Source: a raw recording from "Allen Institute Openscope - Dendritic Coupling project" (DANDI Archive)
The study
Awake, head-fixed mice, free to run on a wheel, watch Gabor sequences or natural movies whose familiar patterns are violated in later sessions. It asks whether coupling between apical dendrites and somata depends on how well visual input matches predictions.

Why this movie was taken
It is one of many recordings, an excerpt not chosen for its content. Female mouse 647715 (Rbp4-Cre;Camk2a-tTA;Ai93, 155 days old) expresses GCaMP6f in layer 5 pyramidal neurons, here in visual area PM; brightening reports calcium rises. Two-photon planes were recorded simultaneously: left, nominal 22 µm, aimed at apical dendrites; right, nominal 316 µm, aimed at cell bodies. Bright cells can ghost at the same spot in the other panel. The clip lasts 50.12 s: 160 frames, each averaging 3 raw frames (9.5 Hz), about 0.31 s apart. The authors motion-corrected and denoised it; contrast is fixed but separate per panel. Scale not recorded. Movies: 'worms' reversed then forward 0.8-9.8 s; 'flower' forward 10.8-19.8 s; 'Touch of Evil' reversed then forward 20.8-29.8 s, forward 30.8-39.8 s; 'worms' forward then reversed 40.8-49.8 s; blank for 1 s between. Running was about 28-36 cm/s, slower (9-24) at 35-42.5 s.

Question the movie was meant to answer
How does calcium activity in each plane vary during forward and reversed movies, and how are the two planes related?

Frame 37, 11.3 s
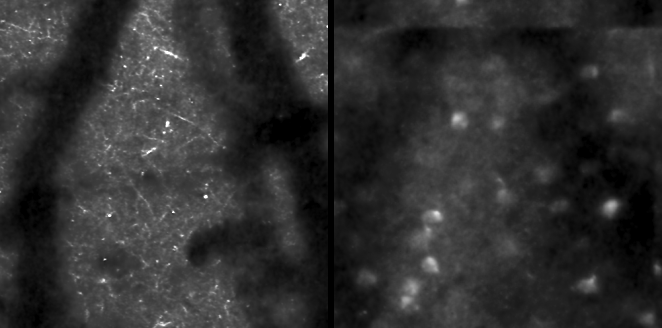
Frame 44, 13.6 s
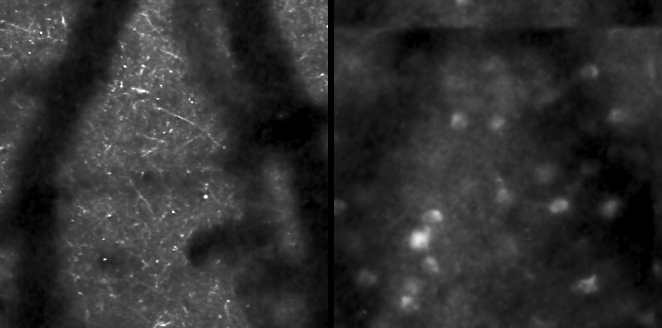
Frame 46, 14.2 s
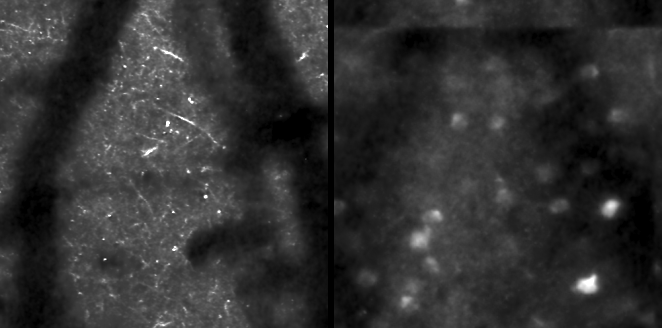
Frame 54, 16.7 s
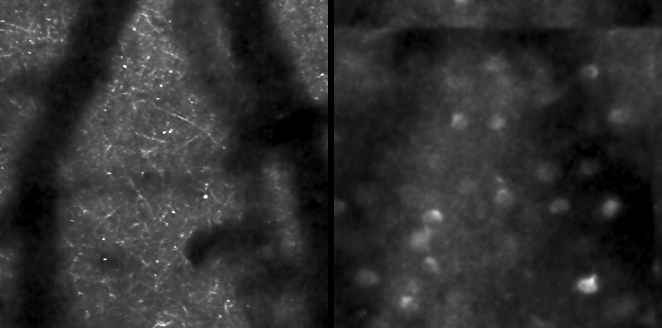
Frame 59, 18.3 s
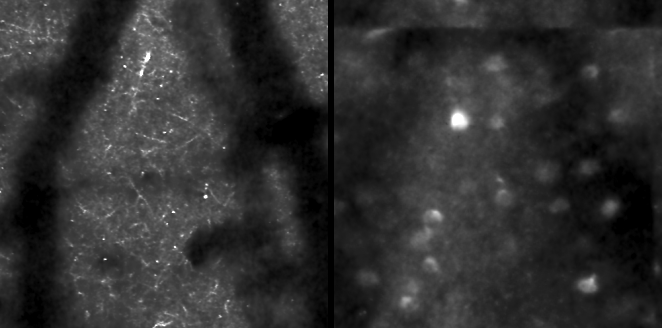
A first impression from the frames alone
One soma and the same four tuft pieces flare together in three different stimulus contexts. Frames show the same four sharp pieces peaking with this soma at about 11.3, 14.2 and 20.2 s: after a movie onset, mid-movie and in a blank. The recurring set suggests one wide tuft and its own soma seen about 300 µm apart, coupled regardless of visual context. In the background's terms, this is a cell where tuft-soma coupling could be compared across prediction states. The soma also rose near 18.9 s without these pieces, so coupling may be graded by burst size. Shared input to separate cells is not excluded.

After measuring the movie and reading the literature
One cell body and its likely distant dendrites
In an awake mouse, one deep nerve-cell body and the same four scattered dendrite pieces near the brain surface brightened together three times out of three, which suggests but does not prove that they are one neuron, while a fourth, smaller brightening of the cell body left those pieces almost unchanged.

A layer 5 pyramidal cell has its body deep in cortex and a tuft of fine branches near the surface. In dense label these look unrelated, so the first question is whether the body and pieces named here go together. Two decisive tests, the full session and a traced trunk, could not be run, and two other sessions of this mouse showed no joint event.

In this clip they do go together, in 3 of 3 tuft events. Keeping only pixels that brightened every time leaves four pieces in one plane and one soma in the other. Because those frames were picked by eye, I repeated the match without them. Clustering 127 tuft units, ignoring somata, returned exactly this set, and the best of 26 somata was this one (0.74, next 0.37; 0 of 152 time shifts as good). Pieces defined from any one event recurred in the other two. Crosstalk fails because the pieces lie 138-200 px from the soma. The authors' denoising, the frame averaging and the clipped display can blur time and amplitude, but would not select these places. The excerpt does limit the count to three events within 9 s.

One neuron seen at two depths is the likeliest explanation (about 0.85), but it is inferred. Two other clusters of 14 also matched a soma beyond every shift, all three displaced up-left as tilted trunks would be; the other 11 matched none. Hidden parent cells are therefore common, and a hidden cell sharing input with this soma remains the main rival. A looser coincidence with some soma arose at 3 of 152 shifts.

The fourth somatic event speaks against the simplest reading. Near 18.9 s the soma rose 25 units and the tuft on average 1.4-2.5 (noise SD 1.6), with two of five blobs rising about 5. About 1.3 s later, a somatic rise of 32 came with 45 in the tuft; rises of 88 and 99 came with 67 and 68, underestimated by clipping. This looks more like a threshold than proportional grading, but one failure cannot establish it, and its cause is untested.

Coupling 'regardless of visual context' is not supported: the 3 events fall at the onset, middle and offset of one forward movie during fast running, and none is in reversed playback.

The kind of result is known. Francioni and colleagues (PMC6974354, opened) found in V1 layer 5 that tuft events are tuft-wide and nearly always somatic, that about 40% of somatic events fade before the tuft, and that visual stimulation and running leave coupling unchanged. What is left is one probable example in area PM. I found no paper from this dataset.

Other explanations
1. The pieces are one tuft whose own soma is out of view and which shares input with this soma. About 0.12. For: only three events; some soma pairs are correlated (H-B 0.69, S-A 0.47); 11 of 14 tuft clusters have no matched soma, so hidden parents are the rule here. Against: r = 0.73-0.74 exceeds every soma pair, and no other soma rises in all three events.

2. The pieces come from several neurons recruited together. About 0.03. Against: 0.83-0.93 between pieces. For: one blob has a slow rise near frame 88 and another a small one near 133.

3. Crosstalk, movement, denoising or display artefact. Below 0.02. Denoising and three-frame averaging can smear time and hide sub-frame order, but would not light distant pieces and one soma selectively.

4. The frame-61 event belongs to an overlapping cell. About 0.1. Against: footprint r = 0.98. For: the frame-65 footprint differs slightly (0.95-0.97), and the background is clipped.

5. The tuft responded weakly at frame 61, near or below detection. Possible: 2 of 5 blobs rose about 5 units.

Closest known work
Nearest, opened in passages: PMC6974354 (Francioni 2019). Layer 5 neurons in V1: tuft signals are widespread and correlated (about 3% branch-specific), almost all tuft events have a somatic event, about 40% of somatic events fade in an amplitude-dependent way before the tuft, and visual stimulation and locomotion do not change coupling. Same: tuft-wide events with the soma, and a smaller somatic event without the tuft. Different: V1, sparse label, structural stack, GCaMP6s for planes 170 µm apart; here area PM, dense Rbp4 label, GCaMP6f, planes nominally 294 µm apart, natural movies, no stack. What is left as new is only the example: one probable pair in PM, matched by coincidence alone.

PMC6639136 (Beaulieu-Laroche 2019): could not be opened; known here through checks as high trunk-soma coupling in V1.

PMC10860604 (Gillon 2024, passages): pattern violations in unmatched soma and dendrite populations.

PMC13537764 (passages): tuft and soma encoding in frontal layer 5; cautions that hemi-trees of one cell can act independently.

PMC10192216, PMC11677229, PMC7001879: openings only, not opened.

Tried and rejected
The first time-shift test used pieces chosen at the soma's own events, so it was partly circular; it is replaced by clustering blind to somata and by pieces from single events. A raw correlation map was blurry from slow decay. Event intersections for the other active somata mostly gave nothing: G and F none, E none over all its events, D none; A one small blob over three events, C one, D2 two. Earlier piece timing at frame 45 can be explained by raster scanning of a partly exposed averaged frame, and frame 64 shows no such order, so no propagation is claimed. The 0.45 correlation outside the events was suspected to come from decay at the clip's start; dropping the first frames leaves 0.43, so it does not, and it falls to 0.27 in quiet periods. Denoising was done by the authors and cannot be undone here. Distances stay in pixels because the scale is not recorded.

